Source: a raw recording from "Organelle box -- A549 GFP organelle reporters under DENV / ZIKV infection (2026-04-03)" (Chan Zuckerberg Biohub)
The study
Live A549 human lung adenocarcinoma cells, each well carrying one GFP-tagged organelle marker, were imaged in 3D every 6 h on a spinning-disk confocal, in two uninfected wells, a dengue-virus well and a Zika-virus well.

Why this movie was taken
It is one of 9 fields filmed with this marker in dengue well C6; Zika (D6) and uninfected (A6, B6) fields share its layout and fixed contrast. The collection allows organelle markers to be compared across conditions; this field was not chosen for what it shows. Left: GFP-tagged MAP1LC3B, a marker for autophagosomes, as a maximum projection that may not span the cells' whole depth, reduced in size, gamma 0.7; the brightest parts can saturate. Right: the same field in label-free phase, one plane. 0.352 µm per pixel. Only 4 frames, at 0, 6, 12 and 18 h after the first; filming began a few hours after virus was added (exact delay and dose not given). No channel reports which cells are infected. Cells can move, divide or detach unseen between frames. Bleaching, drift and focus are uncorrected. Fields of one well may overlap and are not independent replicates.

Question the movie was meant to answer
Do the amount and distribution of the GFP-MAP1LC3B signal, and the cells' shape and number, change over 18 h in the dengue-exposed well, and if so how?

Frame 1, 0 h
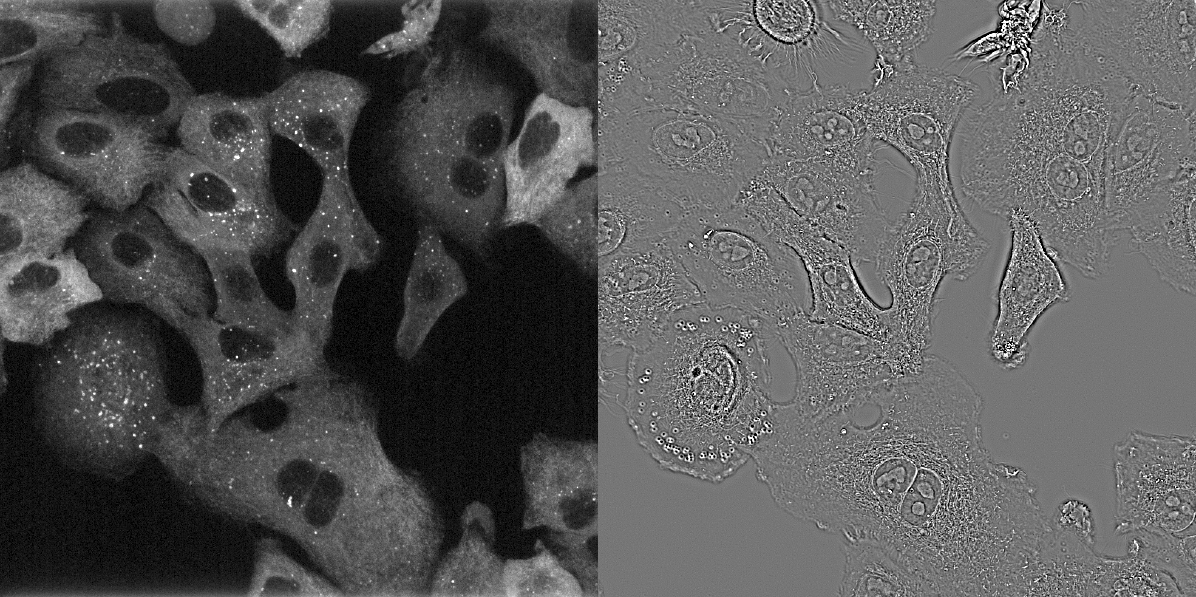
These A549 lung epithelial cells carry GFP-tagged LC3B, which reports autophagy through where it sits. Unlipidated LC3B is spread through the cytosol. When autophagy starts, the conjugation machinery attaches it to phosphatidylethanolamine on growing phagophores, so autophagosomes appear as puncta. They later fuse with lysosomes, where acid quenches GFP, so puncta number reflects the balance of formation and clearance, not the rate of either. In other work, dengue virus, which replicates on ER-derived membranes, induces autophagy and lipophagy [PMC3185800] and can also alter flux. The movie asks whether this balance, or the cells' shape and survival, shifts over 18 h.

At this early stage most cells are spread and attached, with diffuse LC3B in the cytoplasm, darker nuclei and scattered puncta. This need not be a true baseline, because virus was added hours earlier; puncta per cell area already exceed those in three uninfected fields, though fields vary. Autophagosome load differs between neighbours: a broad, rounded cell holds dozens of puncta and, in phase, a peripheral ring of vesicles or droplets, whereas a giant binucleate cell has few, apart from a bright cluster beside its nuclei. One cell has rounded up on retraction fibres, and LC3B fills it with no nuclear shadow; that fits mitosis after nuclear-envelope breakdown, although a rounded, detaching cell could hide its nucleus in projection. A shrivelled remnant nearby is probably dead. Without an infection marker, none of this can be assigned to dengue; stress, cell cycle or reporter level could explain it.

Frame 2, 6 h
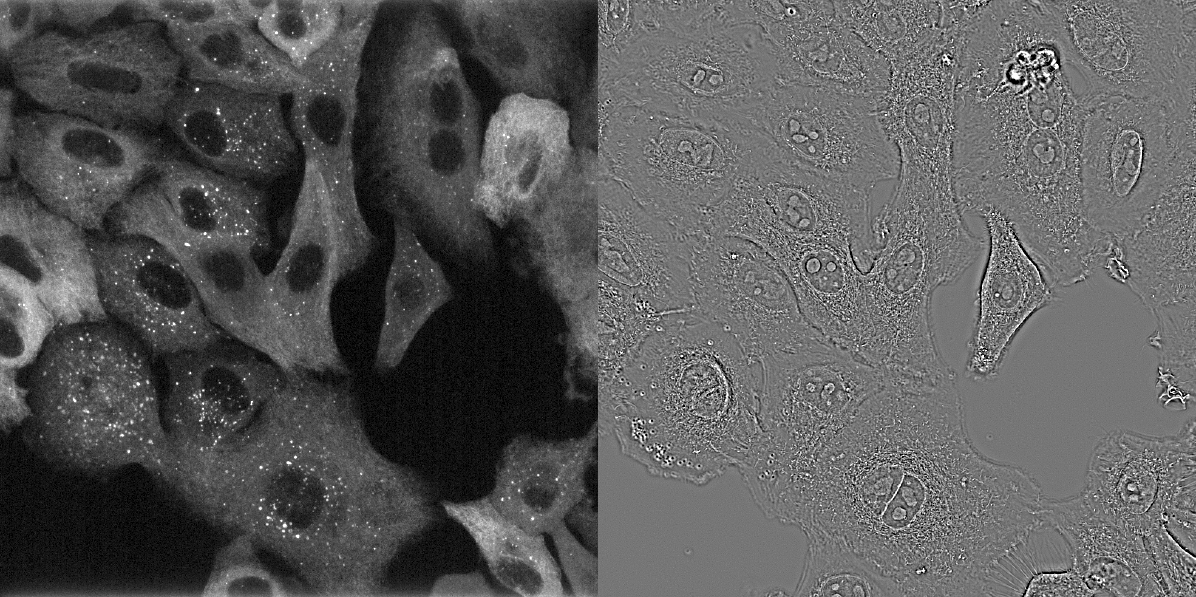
Autophagosome load has risen in some cells but not across the sheet. The giant binucleate cell, previously sparsely punctate, now has many LC3B puncta around its still-paired nuclei, roughly three times as many bright ones as before. A smaller cell at its upper margin has a dense juxtanuclear cluster, and the cell beyond that, next to the broad punctate cell, has gone from a few puncta to dozens. That position fits autophagosomes carried along microtubules toward perinuclear lysosomes, as known in other cells. Either more are forming or fewer are being cleared; LC3B puncta alone cannot say which.

Other cells differ: the isolated spindle-shaped cell keeps a similar sparse load, and the other binucleate cell shows fewer distinct puncta. The broad, punctate cell remains attached, its peripheral vesicles now gathered mostly along one edge. The strongly expressing cell has become shorter, broader and ragged-edged without losing area, so it is more likely changing shape as it migrates than contracting.

The sheet is otherwise motile and largely intact, with neighbours closing the small gaps between them and the large gap shrinking. The rounded cell is no longer seen as such, so its fate is unknown. This patchiness could reflect uneven infection, but ordinary cell-to-cell variation would also fit.

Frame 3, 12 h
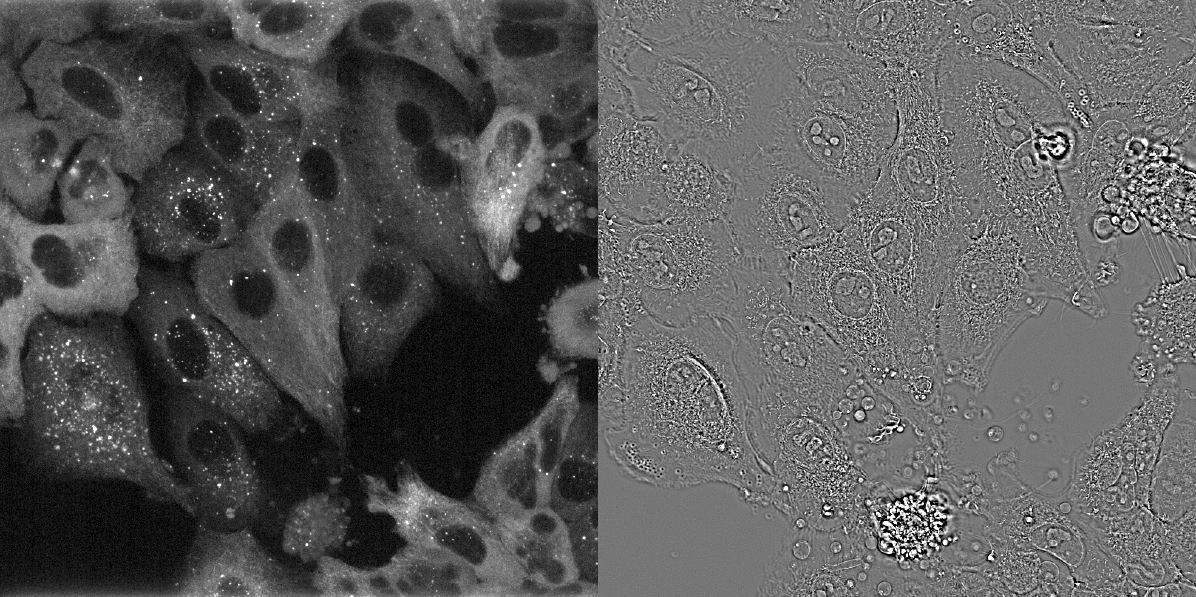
Cell death has now become visible in the sheet. The giant binucleate cell, which had gained LC3B puncta by 6 h, is no longer spread. Close to where its nuclei lay there is a compact, granular, blebbed body amid scattered vesicles, probably its collapsed remains. Another blebbing mass on retraction fibres and a rounded cell with surface blebs have appeared across the gap. Their blebs still hold GFP-LC3B, so some membrane remains sealed, as in apoptosis, although later rupture or another death pathway is possible.

Autophagosome load does not simply predict this fate: the broad punctate cell remains attached and still heavily loaded, as do two neighbours with dense perinuclear puncta. The strongly expressing cell has elongated and gained puncta; a small reporter-filled body at its tapered end could be a bleb, a retracting tail or a fragment of the dying neighbour.

Growth continues alongside death. Where one spread cell lay at 6 h there are two small cells with facing bright LC3B foci at their contact, probably new daughters still joined at, or just parted from, a midbody. The spindle-shaped cell has spread and joined the sheet, so healthy motility continues too. Dengue could contribute to the deaths, but blebbing cells also turn up in uninfected fields, and crowding, imaging stress or ordinary turnover would fit.

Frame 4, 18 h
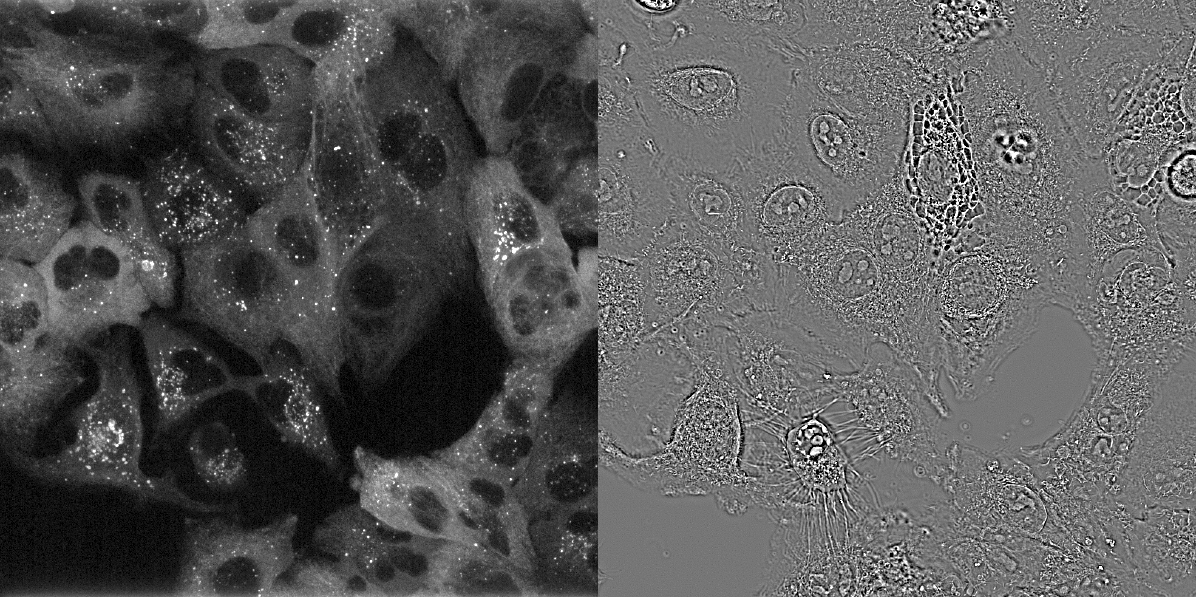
Autophagosome load now rises most across the field, while individual cells diverge further and some remodel their cytoplasm. LC3B puncta per cell area increase by almost half since 12 h although the diffuse signal is slightly dimmer, so brighter reporter does not explain it. The broad punctate cell has retracted, gathering its puncta into a compact juxtanuclear cluster; probably contraction and transport toward the perinuclear region both contribute. The strongly expressing cell is still attached and now holds large, bright puncta beside its nucleus. By contrast, a cell at the gap edge has lost most of its few puncta, so accumulation is not shared by every cell.

Two cells now have mesh-like, heavily vacuolated cytoplasm in phase; the one that can be traced had ordinary cytoplasm 6 h earlier, so the vacuoles formed within that interval. LC3B does not clearly outline them, so they are not simply giant autophagosomes; swollen ER, endosomes or lysosomes are possible. Another cell has contracted on many retraction fibres, through either detachment or mitosis.

The earlier blebbing masses are no longer in place, having probably detached or shifted, since granular masses now lie at the field's margins; the rounded cell may have respread beside the strongly expressing one. Surviving cells keep narrowing the gap, to about a quarter of its area at the first frame. Dengue could contribute, but this field cannot establish that.

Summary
LC3B reports autophagy by moving from the cytosol onto forming autophagosomes. Puncta mark a balance: autophagosomes form, move toward perinuclear lysosomes and are cleared as they fuse with them. At 0 h most A549 cells had diffuse LC3B with scattered puncta, but one broad cell already held dozens. By 6 h the giant binucleate cell and two neighbours had gained many puncta while other cells changed little. By 12 h that cell was no longer spread, with a blebbed body near its former site; elsewhere one cell had probably divided, and the strongly expressing cell had gained puncta. By 18 h that cell carried large, bright juxtanuclear puncta, the broad cell had contracted around its cluster, and two cells had heavily vacuolated cytoplasm. Meanwhile, neighbours kept migrating and narrowed the gap. Autophagosome load thus rose over the field but unevenly: one loaded cell apparently died while others survived, so puncta alone did not predict death.

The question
Yes for LC3B distribution. Distinct puncta per cell area about doubled (roughly 7, 8, 10 and 14 per 1000 µm² at 0, 6, 12 and 18 h), most steeply after 12 h, and many cells gathered them beside the nucleus, while a few stayed sparse or lost them. The diffuse signal did not rise but fell by about a tenth; bleaching and focus are uncorrected, so total amount is uncertain. A second dengue field rose similarly (about 4 to 12), three uninfected fields ended at about 3 to 6, and one Zika field went from about 4 to 7. That makes ordinary time in culture a weaker explanation, but there is one dengue well, few fields and no infection label, so well differences remain possible. Shape changed too: cells spread, contracted, blebbed (12 h) and vacuolated (18 h). Cell number cannot be followed reliably, because cells enter, leave, divide or detach between frames; despite apparent deaths the sheet persisted, and the central gap shrank from about 5,100 to 1,300 µm². Whether more autophagosomes form or fewer are cleared needs a flux test.

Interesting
First, the two vacuolated cells at 18 h could have swollen ER or endolysosomes, perhaps a paraptosis-like state, which Zika causes in other work through ER-derived vacuoles [PMC6971992]. The vacuolation is clear and, in the traceable cell, arose within 6 h; its identity is not. No such mesh was evident in the three uninfected fields viewed, too few to be conclusive. ER and LAMP1 markers, fluid-phase dextran and viral-antigen staining would test this.

Second, the broad cell's peripheral vesicles form a ring at 0 h, lie along one edge at 6 h, are a small patch at 12 h and are no longer evident by 18 h. If they are lipid droplets, lipophagy could be consuming them, as dengue drives in other work [PMC3185800], but the LC3B puncta sit mostly more centrally. Confidence is low; focus or secretion could also explain it. BODIPY imaging with LC3B, with and without bafilomycin, would help.

Third, a refractile clump sits over the upper binucleate cell at 6, 12 and 18 h, possibly derived from the shrivelled remnant at 0 h. It still carries GFP at 6 and 12 h but not at 18 h, as would fit a corpse engulfed and acidified, though leakage from adherent debris would look the same. Confidence is low; z-stacks, frequent imaging and a pH-sensitive corpse dye would distinguish them.

